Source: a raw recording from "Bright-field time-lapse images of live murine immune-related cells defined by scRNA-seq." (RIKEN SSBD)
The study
The depositors filmed single live mouse cells, isolated each with an automated cell picker, and assigned its type by single-cell RNA sequencing. One set covers three cell lines (T cell, leukemia, hematopoietic progenitor), apparently imaged as a mixture (inferred from the file name); another covers primary blood CD4+ T, CD8+ T and B cells.

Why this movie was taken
It is one of many recordings pairing a cell's appearance over time with its sequenced type. This cell was assigned to the hematopoietic progenitor line. No treatment, stimulus or control is recorded; medium, temperature and substrate are unknown. Bright field, 20x objective, one focal plane, no fluorescent marker: grey levels are optical contrast and depend on focus. 30 frames, 1 min apart, 0 to 29 min. Single panel, 32 x 32 µm, 0.08 µm per pixel after 4x bicubic enlargement from 0.32 µm pixels, so fine detail is limited. Contrast is fixed; no frames were dropped or averaged. The crop appears re-centred on the cell in each frame (inferred), so travel across the dish cannot be read. It was not selected for any event and may be uneventful.

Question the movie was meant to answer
What do the outline, size and internal texture of this one live cell look like over 29 min, and do they change?

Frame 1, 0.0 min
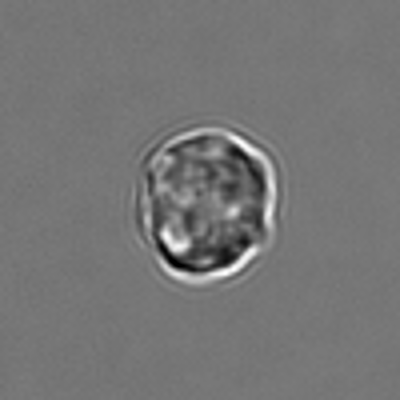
The system is one mouse blood-progenitor cell, assigned by its sequenced transcriptome to the hematopoietic progenitor line. In such cells a large nucleus usually fills most of the volume, leaving a thin rim of cytoplasm with mitochondria, vesicles and ribosomes. Beneath the membrane, an actomyosin cortex sets surface tension; balanced against internal pressure, it keeps an unattached cell nearly round, and local changes in cortical tension or actin assembly can produce blebs, ruffles or protrusions. With no stimulus recorded, the movie asks how much outline, size and contents change spontaneously over 29 minutes.

The cell now looks intact and compact, about 10 by 12 µm, with a continuous refractile edge and no spread lamella, long protrusion or division furrow. Its outline is slightly angular, with a shallow indentation low on one flank, so cortical tension or adhesion is probably uneven around the surface. The interior is heterogeneous: a strongly refractile curved body lies near the lower cell edge and a smaller spot sits on the opposite side. These could be vacuoles, lipid droplets, vesicle clusters or membrane folds; without a label they cannot be told apart, nor can the nuclear boundary be drawn. Nothing here suggests lysis, but one frame cannot establish viability or motility.

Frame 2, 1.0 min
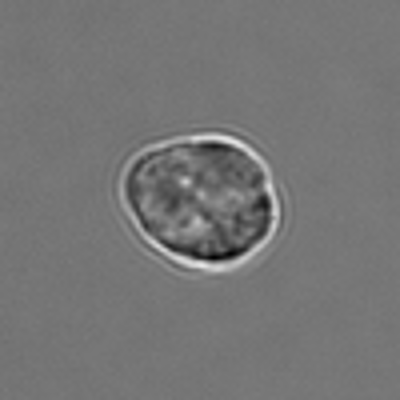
The progenitor remodelled or turned substantially within one minute, while its projected size stayed nearly the same. Its long axis, about 12–13 µm, now lies across the former one, and the angular contour has smoothed into an egg shape with one blunter end. An actomyosin cortex can redistribute tension this fast, relaxing some regions while others contract and pushing cytoplasm between them at roughly constant volume. A loosely attached cell could equally have rolled. A shallow indentation persists on the same flank, but if it is the same one, it has shifted less than the long axis has turned, so rigid rotation in the plane alone fits poorly.

The strongly refractile curved body is no longer visible, and small refractile spots now lie nearer the cell's middle. Rolling or a focus change could hide that body, so its loss does not show fusion, secretion or breakdown. The edge remains continuous, without swelling, a bleb or a furrow.

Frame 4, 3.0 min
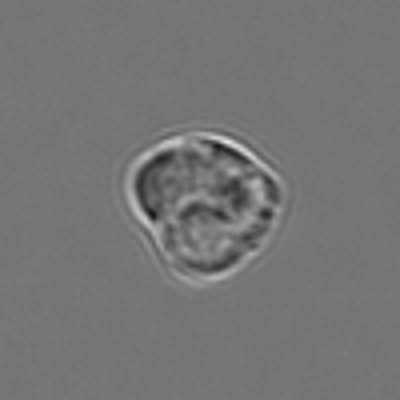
The progenitor is actively deforming its surface, pushing out broad, rounded lobes that change position within a minute. By 2 min one lobe bulged from the upper side and a thin rim extended beyond a sharp inner contour on both flanks. The paired spots in the cell's middle barely moved during that minute, so the edge changed around a fairly stationary interior, which favours surface remodelling over whole-cell rolling for this step. Bleb-like expansion is likely: where the cortex weakens or detaches, pressure pushes membrane outward, and actomyosin then reassembles and pulls it back. Thin actin-driven ruffles could look similar.

By 3 min that bulge has merged into a different contour, with two lobes flanking a notch on the lower flank. An arc now crosses the interior, perhaps the rim of a lobe facing the objective, a membrane fold or the nuclear edge. The spots can no longer be matched, so turning may have contributed here. The notch is one-sided, so it does not indicate a division furrow.

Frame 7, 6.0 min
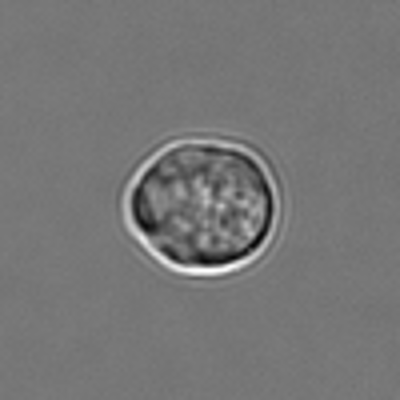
The progenitor cycled through another round of surface lobes, then settled into a smooth ovoid. By 4 min the notch had filled out, and thin crescents lay between a sharp inner contour and the outer edge on two flanks. This fits shallow blebs, with membrane lifted off the cortex and the old cortex perhaps forming the inner line, though folded ruffles remain possible. By 5 min the cell had lengthened along a different axis to about 13 by 10.5 µm, with one tapered end and a crescent still on one flank. By 6 min these had gone, leaving a single continuous edge around a body of about 12 by 11 µm, as if the cortex had reassembled and pulled the membrane back.

The 3 min arc vanished within a minute, which favours a transient lobe rim or fold over a nuclear edge. Fine granules now crowd one half, probably vesicles or mitochondria, but turning or a focus shift could have revealed them. The similar size and intact edge argue against swelling or lysis.

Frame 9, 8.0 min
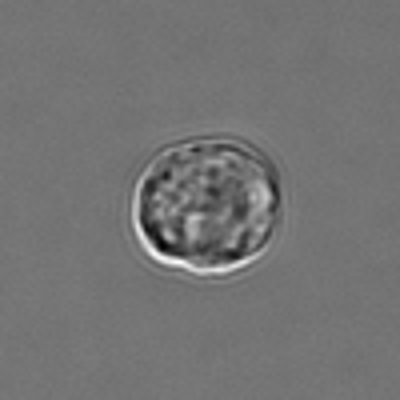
The progenitor keeps redistributing tension around its surface, so the smooth outline at 6 min was a brief pause, and my earlier "settled" was too strong. By 7 min it has lengthened across its former long axis, to about 12 by 10.5 µm, with one flattened flank ending in a blunt shoulder. By 8 min it is rounder, and a small step indents its lower edge while a thin, faint rim lies outside a dark inner contour on the opposite upper flank. That rim is probably another shallow bleb or fold, and the step may mark where a bulge meets a stiffer stretch of cortex.

The granules regroup each minute and refractile patches appear by 8 min, one beside an edge. This is too fast to follow individual organelles, and cell turning could explain it as well as internal flow. The edge halo also weakens on the upper side, so tilt or focus may exaggerate the rim. Projected size barely changes, consistent with deformation without swelling.

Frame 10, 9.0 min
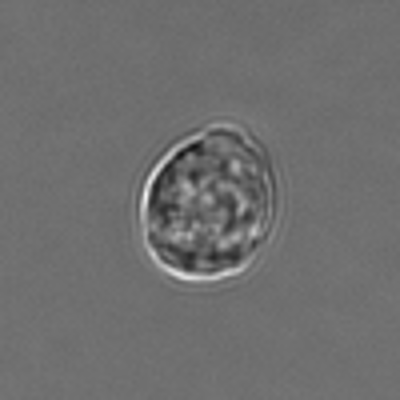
The progenitor has pushed out its clearest bleb so far, a low dome about 3–4 µm wide at the upper end, meeting the neighbouring edge at a sharp shoulder. The dome's interior is smoother and has fewer granules than the body, as expected if fluid cytosol enters first while organelles lag behind the old cortex. This strengthens the bleb reading over a thin actin ruffle, although no membrane or actin label confirms it. Next to the dome, a double contour now follows the flank down; the rim seen at 8 min may have spread along this side, or a new bleb may have formed there.

The body has meanwhile lengthened toward the dome, from about 11.7 by 11 µm to 12.4 by 10.4 µm. Its projected area is nearly unchanged, so cytoplasm was probably redistributed without swelling. The step on the lower edge has smoothed out, perhaps through retraction there, though cell turning could also have moved it out of view.

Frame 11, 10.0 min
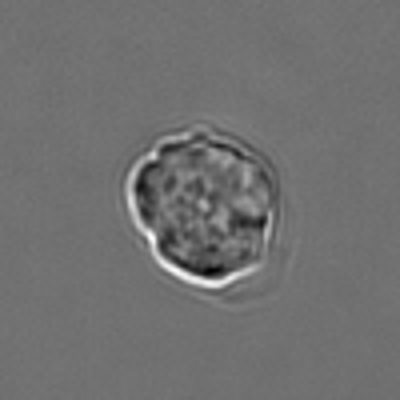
The progenitor has gone from one dominant bleb to several surface lobes at once, suggesting that its cortex is now yielding or contracting unevenly around much of the perimeter. The 9 min dome is no longer distinct. The upper edge is scalloped with a small peak about 1 µm high, and the formerly smooth flank opposite the double contour bulges as a lobe 6–7 µm long between two notches. Those notches probably mark places where the cortex still holds the membrane while neighbouring stretches give way.

On the lower side opposite that lobe, a very faint arc lies about 2.5 µm beyond an angular corner. The edge halo elsewhere sits only about 1 µm out, so this is probably a real extension of the cell, either a thin sheet or a bleb rim out of focus. A dark band runs inward from the nearby edge, possibly a fold between lobes. The body has broadened to roughly 12.5 by 12 µm; flattening or focus could explain this without swelling. The paired notches do not align with a furrow across the cell.

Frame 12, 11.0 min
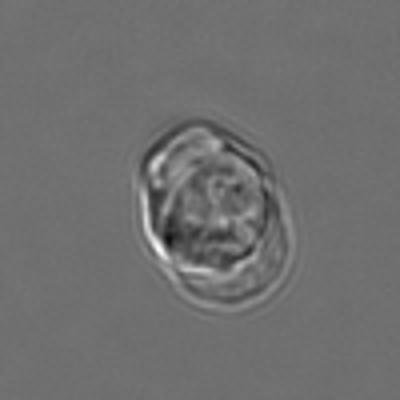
The progenitor now carries protrusions on two opposite sides of its granular body. The broad lower lobe spans about a third of the perimeter and reaches about 2.7 µm beyond the dense body. It lies where the faint arc ran at 10 min, and since that arc was already about 2.5 µm out, the lobe has mainly thickened or come into focus rather than grown outward. The former edge persists inside it as a sharp, angular line, as expected if membrane peeled away from an old cortex and cytosol filled the gap. The lobe's pale, sparsely granular contents fit this, although a broad actin-driven lamella could look similar.

The upper side carries a pale cap roughly 2.5 µm deep, set off from the granular body by an inner arc. Its rim shows the opposite edge contrast to the lower lobe, so the two probably lie at different heights. The arc is probably the base of this cap or a fold, though a nuclear edge is not excluded. The flank below the cap has lost its notches and straightened, perhaps under rising tension. The cell is now about 15 by 11 µm. Its larger projected area may reflect thin spreading rather than swelling, and its outer edge remains continuous.

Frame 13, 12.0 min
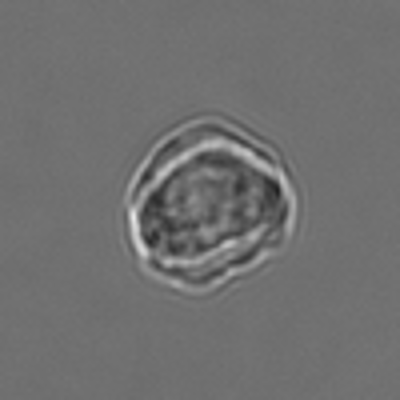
The progenitor still carries lobes on opposite flanks, now similar in depth, with its granular body flattened between them. The lower lobe has become shallower, from about 2.7 µm to 1.6–2.5 µm, and its smooth, round rim has turned wavy, with a shallow concavity on one side. In other blebbing cells, expansion ends after 10–30 s and a new cortex then contracts the membrane over 1–2 min (PMC4632591); that fits a rim being drawn in. Across the cell, a pale crescent about 2 µm deep, with few granules, lies outside a continuous inner line. The cap on this side was at least as deep at 11 min, so the crescent is probably the same protrusion with its rim now in better focus. That would make the cap's arc a lobe boundary rather than a nuclear edge. Because both sides were already extended, nothing here shows cytosol passing from one to the other.

The granular body is now a flattened oval, roughly 12 by 9 µm, meeting the outer edge at both ends, as if squeezed from two sides. Its granules fit a turn of about 40° only weakly, so turning could also explain this reshaping. The outer edge remains continuous.

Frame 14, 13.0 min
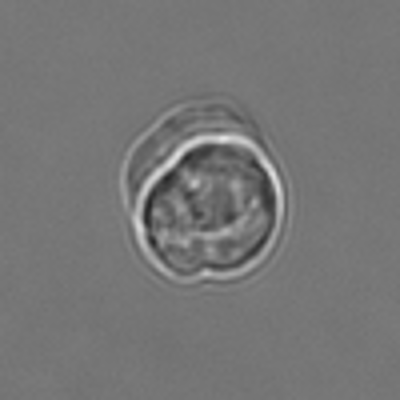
The progenitor has extended its upper protrusion from about 2 to 3 µm, covering roughly a third of the perimeter, and this now looks like a thin sheet. Its rim has only about a sixth to a third of the contrast of the body edge, which runs unbroken beneath it, and faint lines follow the rim inside. Blebs typically swell as spheres (PMC3989058), so one this wide should be thick and strongly refractile. A flat, actin-driven lamella is therefore at least as likely as cytosol pushing into a bleb, though tilt or focus may weaken the rim. Other cells can make both protrusion types at once (PMC3989058).

The lower lobe has lost its pale, separate look: granular cytoplasm now reaches a smooth, strongly refractile edge, broken by one small notch. The former inner boundary survives only as a fainter arc about 3 µm inside. The old cortex may have come apart and let organelles in, so the lobe was perhaps absorbed into the body rather than simply drawn in, as I read it at 12 min. Turning could also explain this, and the arc could be a nuclear edge. The body has rounded to about 11–12 µm across, and the lone notch does not indicate division.

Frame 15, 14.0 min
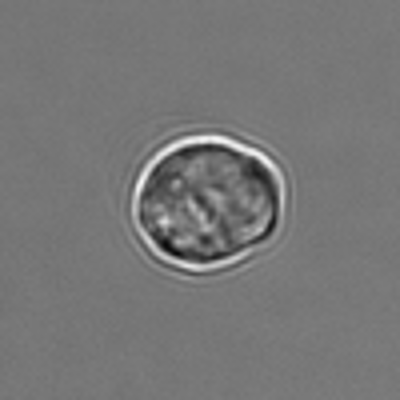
The progenitor has taken back most of its protrusions and returned to a compact ovoid, probably as actomyosin contracted or the thin sheet's actin was dismantled. The upper crescent, about 3 µm deep a minute ago, no longer has a distinct rim, and one continuous, strongly refractile edge surrounds a body of about 12 by 10.5 µm. Very faint lines remain up to about 3 µm outside the same upper flank, so a thin remnant of the sheet is probably still there, out of focus. Because the body did not enlarge, the lobe was more likely emptied and drawn in than filled by organelles. This near-return to the 6 min size supports thin spreading, not swelling, as the cause of the larger area at 11–13 min.

The lower notch and the internal arc have also vanished. The arc's loss favours a remnant of old cortex or a fold over a nuclear edge. A shallow dip and a sharper step now flank a low bulge, roughly 8 µm wide, at one end, so cortical tension is probably still uneven. These off-centre indentations do not form a division furrow.

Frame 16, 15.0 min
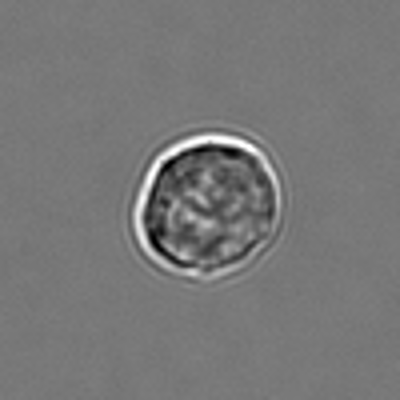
The progenitor has become rounder, probably because its reassembled cortex now carries more even tension and pulls the surface toward its smallest area. The ratio of longest to shortest width has fallen from about 1.14 to about 1.07, leaving a body of roughly 11.5 by 10.8 µm that is still slightly oval. Its projected area is almost the same, so its contents were redistributed rather than gained or lost. The dip and step that flanked the low bulge have smoothed out, no lobe or pale crescent has formed, and the faint lines left outside the upper flank at 14 min have gone, completing the withdrawal there.

Blunt corners remain on the upper side, and the lower edge comes to a small peak with a dark gap in its inner line. That peak may be a small new bleb or a fold left by retraction, and it is too small to tell which. The edge is less refractile on the lower flank beside it, so tilt or focus may contribute. The interior's granules have regrouped again, which could reflect internal flow or turning.

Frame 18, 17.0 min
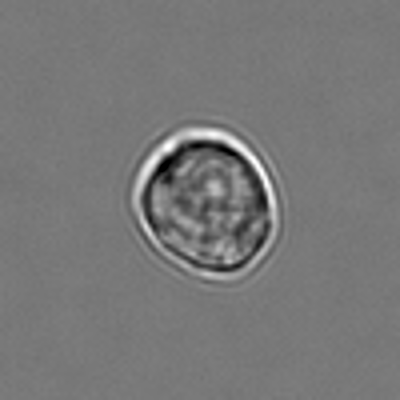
The progenitor's partial rounding did not hold: its cortex soon pulled unevenly again, and the cell then relaxed into a tilted ovoid. By 16 min the lower edge had been drawn into a shallow dent, and beside it a low lobe about 6–7 µm wide bulged toward a blunt corner on the neighbouring flank. The dent formed close to the 15 min peak, so that peak may have been a fold at a contracting site, though its place cannot be matched exactly.

By 17 min the dent has filled out and the corner has softened, leaving a body of about 12 by 10.5 µm with a small step on the upper flank. A refractile spot near the middle and an oblique dark band beneath the former lobe seem to persist from 16 to 17 min, each within 1 µm. This weakly favours cortical reshaping over a large roll, but the finer granules do not keep their arrangement, so internal flow or some turning remains possible. Faint arcs around the spot could be nuclear structure or diffraction. Projected area barely changes and the edge stays continuous.

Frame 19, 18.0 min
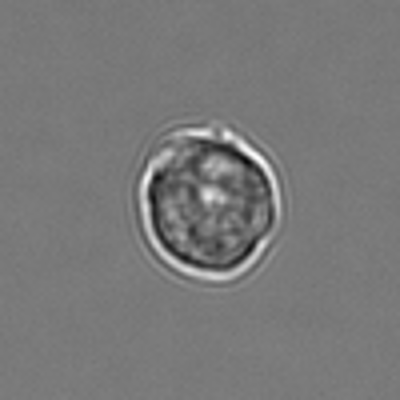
The progenitor's cortex is giving way locally again, raising a shallow lobe on the upper flank right beside the small step seen at 17 min. The lobe is about 6 µm wide and 1 µm deep. Its rim is faint where it rises past a short refractile segment left inside it, probably a piece of the former edge or a fold. Granules appear to continue beneath the rim, so any old cortical boundary there is incomplete. The lobe's other end meets the flank at a tiny peak with a dark gap, perhaps a pinched fold.

On the opposite lower flank a step now bounds a low bulge, while the formerly flattened stretch beside the lower end has rounded out. The body stays about 12 by 11 µm, which fits redistribution without swelling. A refractile spot near the middle may persist, shifted by under 1 µm, but a single spot so close to the centre says little about turning, and the other granules have regrouped. The arcs around it have gone, weakening the nuclear reading, though a slight tilt could hide them.

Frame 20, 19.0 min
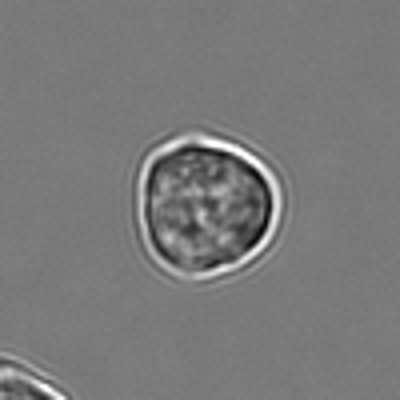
The progenitor has drawn in its latest lobe, and its cortex now holds the surface in a compact, rounded triangle. The shallow lobe on the upper flank was present at 18 min but not at 17 or 19, so it lasted less than 2 min, and a continuous refractile edge replaces both its faint rim and the short segment inside it. Blebs in other cells expand over 10–30 s and retract over 1–2 min (PMC4632591), so this lifetime fits one. Actomyosin probably reassembled and contracted there, leaving a straighter flank between two blunt corners. Tension is still uneven: a weak, pale peak persists at the upper end, perhaps the remains of the pinched fold, and a slight dent marks the lower flank. The body is about 11.5 by 11 µm, with projected area unchanged, so there is no swelling, and no furrow appears.

The central refractile spot can no longer be matched, so turning or internal flow probably contributed.

A second cell of unknown type now reaches into view, about 13 µm away edge to edge. With the crop centred on the progenitor, the two have moved at least 3 µm relative to each other, but which one moved is unreadable. No contact is visible.

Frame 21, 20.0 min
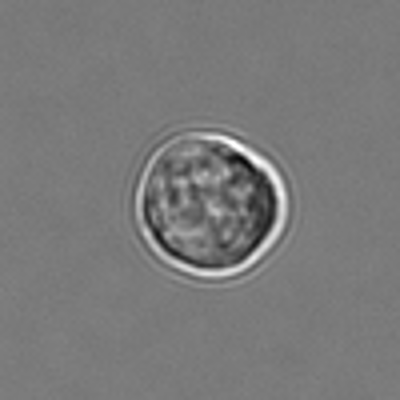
The progenitor is probably letting its cortex relax along one upper flank while pulling in the neighbouring one, turning the rounded triangle at 19 min into a rounder body with one flattened side. The former blunt corner has filled out into a smooth arc with a thin, weak edge and almost no dark inner line, so this margin is probably thinner or tilted. Granules reach close to it with no old boundary holding them back, which fits a broad bulge of the whole cytoplasm better than a fresh, clear bleb. On the neighbouring flank, the edge dips shallowly over a thick dark band, perhaps a contracting stretch or a fold.

The upper peak and lower dent have smoothed out. The body, now about 12 by 11.7 µm, is slightly broader; thinning could account for this without swelling. The regrouped granules leave turning possible.

The second cell has left the view, so the two moved at least another 3 µm relative to each other, with no contact seen.

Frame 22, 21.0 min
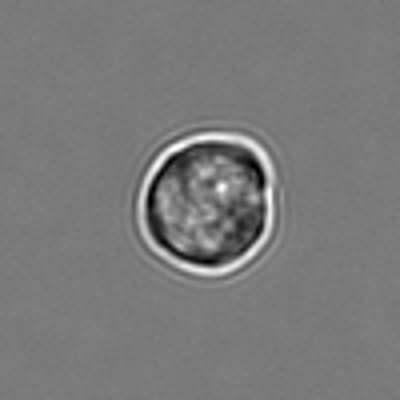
The progenitor has pulled itself into a more compact body, probably because its cortex contracted along the upper flank that had relaxed at 20 min. That margin, then thin and weak, has drawn in and now carries a strong edge and a continuous dark inner line. The body measures about 11 by 11.5 µm instead of 12 by 11.7 µm. A smaller outline within a minute more likely means a taller cell than lost volume, supporting the earlier reading of a thin or tilted margin, though focus may contribute.

The neighbouring flattened flank has filled out into a blunt shoulder, which ends at a small, sharp notch with a straighter flank below it. A thick dark band lies just above the notch, close to the 20 min band. It may be the same fold or contracting stretch, now narrower and deeper. The notch is one-sided, so it is not a division furrow.

A strongly refractile spot has appeared near the middle, but cannot be matched to earlier granules, so turning remains possible.

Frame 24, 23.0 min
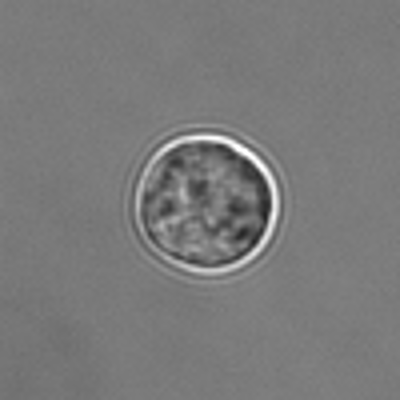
The progenitor went through another short cycle of uneven contraction, then relaxed into its roundest outline so far. By 22 min its cortex had drawn the body into a blunt pear of about 11.4 by 10.3 µm, tapering at the upper end between straightened flanks and flattened at the lower end. The side notch had gone. A pale arc inside one upper flank was probably a fold or lobe rim, since it was absent a minute before and a minute after.

A refractile spot lay about 3 µm, and a thick dark patch about 5–6 µm, from where similar features were at 21 min, both displaced in the same rotational sense by roughly 80–100°. If they are the same, part of the cell turned or its contents circulated. The other granules do not follow at that angle, so a simple turn of the whole interior is not supported.

By 23 min cortical tension has probably evened out: the body is about 11 µm across, its widths differing by only about 2%, with a slight flattening on one upper flank. The spot is lost and the dark inner line has thinned, so tilt or focus may contribute. Neither swelling nor a furrow appears.

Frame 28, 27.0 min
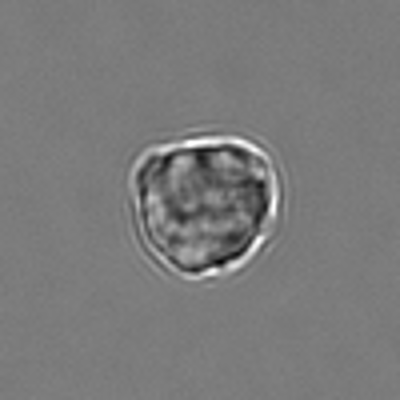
The progenitor completed its rounding and then lost it, as its cortex went from nearly even tension to the most angular outline since the large lobes were withdrawn at 14 min. At 24 min it was an almost perfect circle about 11.3 µm across with a uniformly strong edge, the roundest state so far. By 25 min it had blunt corners around a lozenge, and by 26 min one upper flank had straightened while a faint double contour ran along the lower flank on that side.

The largest change came in the last minute. The upper side is now flat, the lower end comes to a blunt point, and a small pale lobe sits at one upper corner outside a dark inner line, probably a shallow bleb. On the opposite lower flank, the refractile edge fades over about 1–2 µm beside a pale patch, perhaps another bleb or a fold. The edge is thinner overall, so tilt or focus may contribute. Projected size stays near 12 by 11.5 µm, so rounding was again temporary, without swelling or a furrow.

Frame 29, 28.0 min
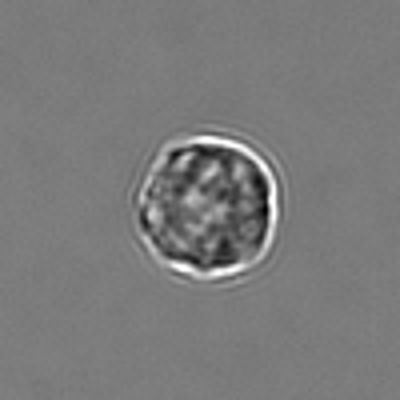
The progenitor is rounding up again, probably because actomyosin has reassembled and contracted along the stretches that had given way at 27 min. The small lobe at the upper corner has been drawn in, leaving a straight, oblique flank. Across the cell, the gap in the refractile edge has closed into a smooth, continuous arc, which favours a brief bleb or fold there over lasting membrane damage. The double contour on the other lower flank has also largely gone. The body is slightly more compact, about 11 by 11.3 µm, more likely from becoming taller than from losing volume.

Recovery is uneven. The oblique flank keeps a weak, broken edge down to a blunt corner, so it may be thin, tilted or still relaxing. The lower end forms a small peak where the dark inner line breaks, much as at 15 min, perhaps a pinched fold. Granules look sharper and have regrouped, so turning or focus probably contributes. A ring about 1 µm across near the smooth flank could be a vacuole or diffraction.

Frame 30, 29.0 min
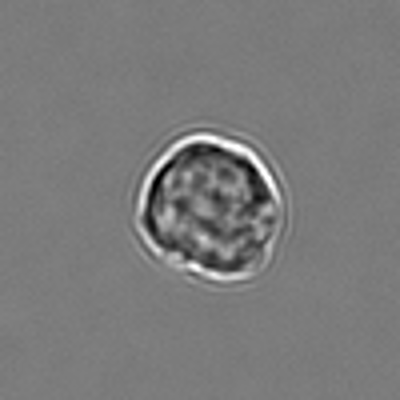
The progenitor has regained tension along one flank and yielded on the opposite one, so the rounding under way at 28 min did not complete. The oblique flank now curves smoothly under a strong edge and thick dark inner line, probably because actomyosin reassembled there. Across the cell, the smooth arc has become a straight stretch ending in a low bulge about 3 µm wide, with a faint edge, a broken inner line and a step below. Granular material reaches its margin, so this is probably a bulge of whole cytoplasm or a tilted margin rather than a clear bleb.

The lower peak is gone, but a pale patch 1–2 µm wide interrupts the edge nearby, perhaps a small bleb or fold. Turning could contribute, and the ring cannot be matched securely.

The body is about 11.2 by 11.7 µm. Over 29 minutes, outline and texture changed repeatedly, while size returned to 11–12 µm after brief spreading. This fits continuous cortical remodelling without visible division or lysis; its trigger remains unknown.

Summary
This mouse blood progenitor probably owes its shape to a contractile actomyosin cortex balanced against internal pressure. Where the cortex weakens, membrane and cytosol can bulge outward; where it reassembles and contracts, the surface is drawn back. The cell began compact and slightly angular, then raised shallow lobes at 2–5 min and became ovoid by 6 min. Its largest protrusive burst followed: a low dome at 9 min, several lobes and a faint outer rim at 10 min, protrusions about 2.5 µm deep on two opposite sides at 11–12 min, and a thin upper sheet about 3 µm deep at 13 min. By 14 min the body was compact again, with only a faint trace of the sheet, gone by 15 min. From then on it alternated between smaller deformations and rounder states, becoming nearly circular only at 23–24 min, turning angular at 27 min and still uneven at 29 min. Without actin, myosin or membrane labels, the cortical mechanism remains an inference, and turning probably contributed to some changes. The cell showed no division, lysis or lasting swelling.

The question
Outline and internal texture change repeatedly, while size changes little overall. The outline ranges from lobed (9–13 min) through ovoid (6, 14 min) and nearly circular (23–24 min) to angular (27 min). Projected size is usually about 10.5–12.5 µm across, reaching about 15 by 11 µm at 11 min before returning. The interior stays granular, but its spots and patches regroup within a minute or two: in most intervals the pattern matches the next frame no better than an unrelated one, at any in-plane turn. The movie answers the question clearly for outline, fairly well for projected size, and only partly for texture, because turning, focus and limited resolution mix with real organelle movement. Volume, nuclear boundary and travel cannot be read, and one cell cannot represent its type.

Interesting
1. The cell extended large protrusions on nearly opposite sides at the same time (11–12 min); the upper one then persisted as a thin sheet while the lower merged with the body (13 min). Their depths did not trade off, so exchange of cytosol between them is not shown. Confidence is moderate for the sequence and low for any coupling. Membrane and myosin labels, imaged in 3D every few seconds with and without blebbistatin, would test it.

2. Protrusions may be of more than one kind. Small lobes seen in a single frame (9, 18 min) fit blebs, which in other cells expand over 10–30 s and retract over 1–2 min (PMC4632591). The wide, pale, low-contrast sheet at 13 min fits an actin-driven lamella at least as well, and cells elsewhere can form both together (PMC3989058). Granular bulges (20, 29 min) may be whole-cytoplasm bulges or tilted margins. Confidence is moderate for the blebs and low for the rest. Actin, membrane and mitochondrial labels could separate them.

3. The near-circular state lasted only a minute or two (23–24 min), so cortical tension may fluctuate persistently. Three other progenitor recordings in the set also changed outline from minute to minute, so this is not peculiar to this cell. Confidence is moderate for the shape changes and low for any rhythm or link to cell type. Longer recordings of many sequenced cells, with controlled temperature and adhesion, would show whether this is intrinsic or a response to handling.

